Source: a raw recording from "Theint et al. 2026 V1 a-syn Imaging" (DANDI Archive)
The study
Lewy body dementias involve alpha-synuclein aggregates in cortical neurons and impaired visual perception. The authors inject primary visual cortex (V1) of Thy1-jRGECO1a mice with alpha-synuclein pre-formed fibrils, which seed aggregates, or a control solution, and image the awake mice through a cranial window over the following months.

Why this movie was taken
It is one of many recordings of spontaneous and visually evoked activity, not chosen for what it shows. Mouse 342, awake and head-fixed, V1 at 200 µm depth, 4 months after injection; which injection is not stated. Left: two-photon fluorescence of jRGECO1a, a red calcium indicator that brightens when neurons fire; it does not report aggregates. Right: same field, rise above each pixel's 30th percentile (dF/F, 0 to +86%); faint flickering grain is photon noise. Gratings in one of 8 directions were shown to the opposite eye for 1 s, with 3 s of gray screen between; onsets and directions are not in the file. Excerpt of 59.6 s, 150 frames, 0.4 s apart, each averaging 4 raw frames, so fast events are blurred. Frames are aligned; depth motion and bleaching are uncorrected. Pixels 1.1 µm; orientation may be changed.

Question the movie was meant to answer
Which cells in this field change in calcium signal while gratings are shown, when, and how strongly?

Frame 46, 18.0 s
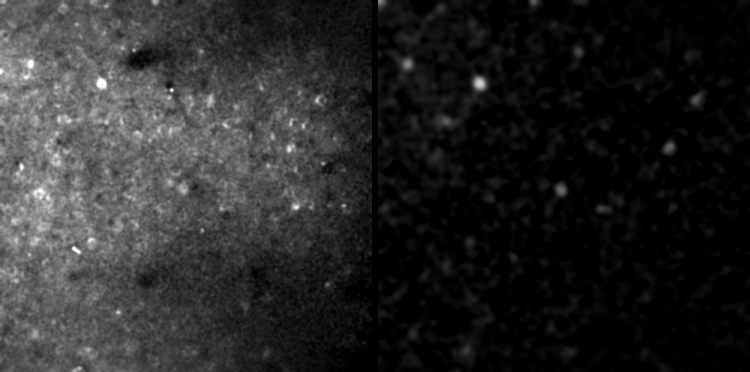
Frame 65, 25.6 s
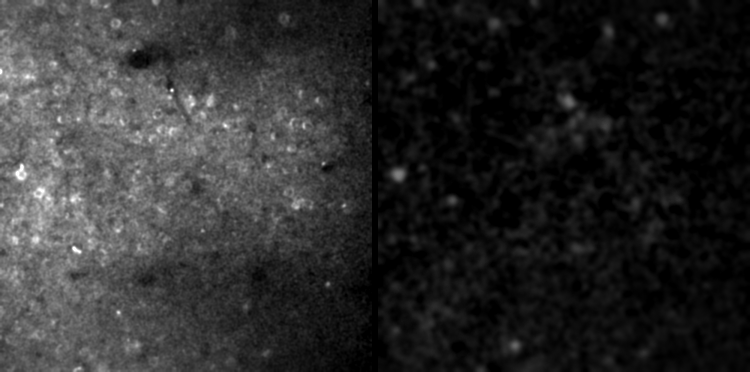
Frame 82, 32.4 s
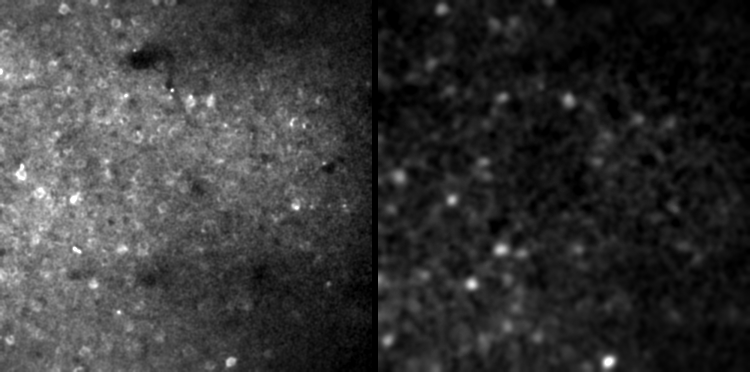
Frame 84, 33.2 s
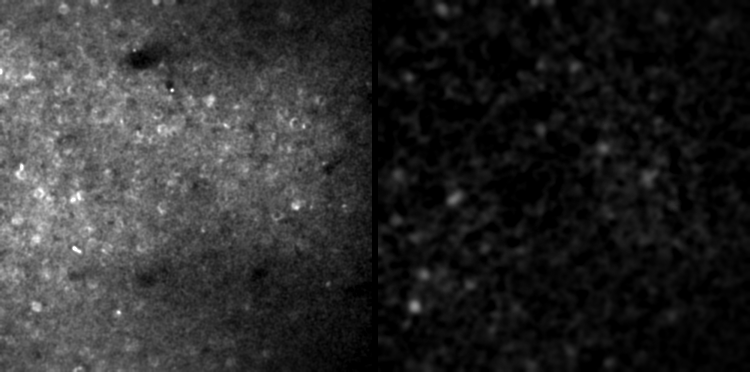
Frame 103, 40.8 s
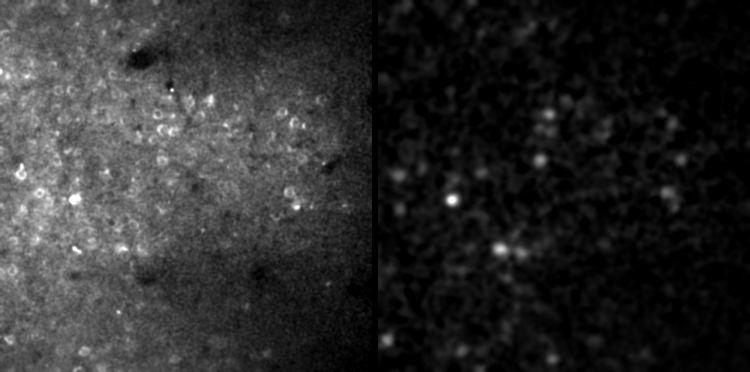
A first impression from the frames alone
A corner neuron is bright just when the rest of the field dims. Seen: a soma at this same place is raised at 18.0, 22.0 (weak), 34.0, 38.8 (strong, with a neighbour, while the field is nearly black), 42.4 (weak) and 50.8 s. Counted from the 4.0 s series of field drops (2.0, 6.0 ... 58.0 s), every sighting falls 0 to 0.8 s after a drop or predicted drop. Only about a quarter of the sheet frames fall in that window. 18.0 and 50.8 s belong to cycles 32 s apart. Inference: this neuron is driven when most of the field is suppressed or loses drive, so it is a good candidate for a grating-on cell if the drop marks grating onset. A common focus shift should not brighten one cell while dimming the field, although a cell lying just off the focal plane could do so. The notes do not single out this cell or its phase. The phase was picked after looking, and only sampled frames were checked.

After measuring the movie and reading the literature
Corner neuron fires on the grating clock
One neuron in a mouse's visual cortex brightens at a preferred point of the 4-second stimulus cycle (its peak fell there in 12 of 15 cycles), but whether the grating's start or its end drives it is not settled.

What cannot be tested comes first: there are no stimulus times, no z-stack and only 15 trials, so whether the grating's onset or its end drives this neuron is open.

The first reader saw a soma near the top-left corner light up when the rest of the field dimmed, and proposed a grating-on cell. The soma is real and raised at 6 of 6 sightings. A seventh event, at 26.0 s, was not on the list. Its maximum falls at 2.0-3.2 s of the 4 s cycle in 12 of 15 cycles. In the nine cycles the reader did not use, the same window is raised (p = 0.006), falling to p = 0.047 without 26.0 s; a stricter held-out contrast gave t = 1.1. Strong responses occur in 7 of 15 cycles only, all in the middle of the clip.

The cycle is most likely the stimulus: 27 of 153 cells lock to 4 s here and 12-39% in four other grating movies, against 4 of 153 in one spontaneous movie processed the same way. So locking is common here, and neither averaging nor excerpting explains it. More unusual is the sign: 34 of 153 cells rise while the field falls, and this one ranks second.

"Just when the field dims" is too strong. The cell was quiet at seven field drops and fired at 26.0 and 34.0 s without one. Cell and field share a clock but are otherwise unrelated (r = 0.04). With a flat focus measure, a focus shift is unlikely.

For onset or offset I looked for direction information. Patterns repeat eight trials apart at 2.4-2.8 s, weakly to 3.6 s, and not at 0-1.6 s; the result survives leaving out any pair and the ten strongest cells. The target overlaps or leads that window, favouring onset. Against this, the population carries no such signal at 2.0 s, where the target peaks in four of seven strong cycles; the target does not repeat at lag eight (r = -0.39); and counted from recording start the window in four other movies falls elsewhere. I put ON at 50%, post-stimulus at 35%.

The background falls 5-7% in the lower field and about 1% in this corner. Surround suppression would fit but is untested. Only in this movie, not in four others, is the field dimmer in the direction-informative window.

Grating-responsive Thy1-jRGECO1a cells are established, as is surround suppression. The source paper could not be opened. This is probably an ordinary stimulus-locked neuron. Nothing here bears on synuclein, because the injection is unknown.

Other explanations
1. OFF or post-stimulus neuron (about 35%). For: counted from recording start, the direction-informative window in the four other grating movies is at about 3.75-0.95 s (weak in 964: p = 0.013-0.017), while the target fires at 1.95-3.1 s, after a 1 s grating would have ended. Here the field rise at about 3.5 s also falls at a similar recording phase to several others. Against: in this movie the direction-informative window is itself at 2.35-3.55 s, so the trigger may differ; it is undocumented.
2. Chance alignment or arousal-linked bursts (about 10%). For: strong events only at 16-52 s; held-out support falls to p = 0.047 without one event; the cell was picked from 153. Against: corrected p about 0.02-0.03; 6 of 9 held-out cycles peak in the window.
3. Focus or XY shift (under 3%). Template correlation is flat over the cycle (0.777-0.787) and 0.759-0.787 at events; two event frames (86, 128) are among the ten lowest, but others are average; residual XY shift at most 0.4 px; cell quiet in seven drops. No z-stack.
4. Processing artefact (under 2%). Unsubtracted signal gives the same fold, 17-18% against 2-4%. Averaging four frames gives exactly ten bins per cycle, so a rig rhythm at 4 s could mimic locking; the spontaneous movie, processed alike, shows 4/153 locked cells. Averaging blurs onsets by up to 0.4 s and the clip holds 15 of about 37 trials. It cannot create one bright soma.
5. Monitor light: the drop scales with local brightness, not a constant offset; a small share of the dip is not excluded.

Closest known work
Nearest: PMC6181368 (opened). Thy1-jRGECO1a layer 2/3 V1 cells show tuned responses to gratings in eight directions. Same: line type, indicator, stimulus class. Differs: anesthetized mice; the passages read describe no cell active against a falling field. What is left as new is only this one cell and this field's sign, not a new kind of response.
PMC3661981 (opened): most awake V1 neurons are suppressed by large stimuli; a possible basis for the dip, but electrophysiology; it also found only 3 of 215 neurons decreased by stimuli during running, which does not favour wide net suppression in running mice.
PMC5519560 (opened): V1 neuropil is strongly modulated by gratings, generally more than somata; here the background falls instead.
PMC6971207 (opened): somatic and neuropil grating responses change in opposite directions with familiarity, in layer 4 over days.
PMC4537103, PMC6098074 (abstract openings only): leads on post-stimulus or cell-type effects, untested.

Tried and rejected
Focus or XY motion as cause (first script failed). "Field dimming triggers the cell": rejected. "18.0 and 50.8 s mark one direction 32 s apart": that pair matches (+39, +32%), but 6/38, 22/54 and 26/58 s do not, and lag-8 r = -0.39. Neighbour as partner: rejected (r = 0.11). Recording start as a guide to grating onset: conflicts with the direction test here, left open. The target's phase as special: rejected; 10-17 of 153 cells pass p<.01 for each of five windows spread over the cycle, 10 of 153 for the target's own, against 0-4 of 153 in the spontaneous movie. Lag-8 tests covered ten phases per movie uncorrected; the spontaneous movie has one p = 0.0145 by chance.

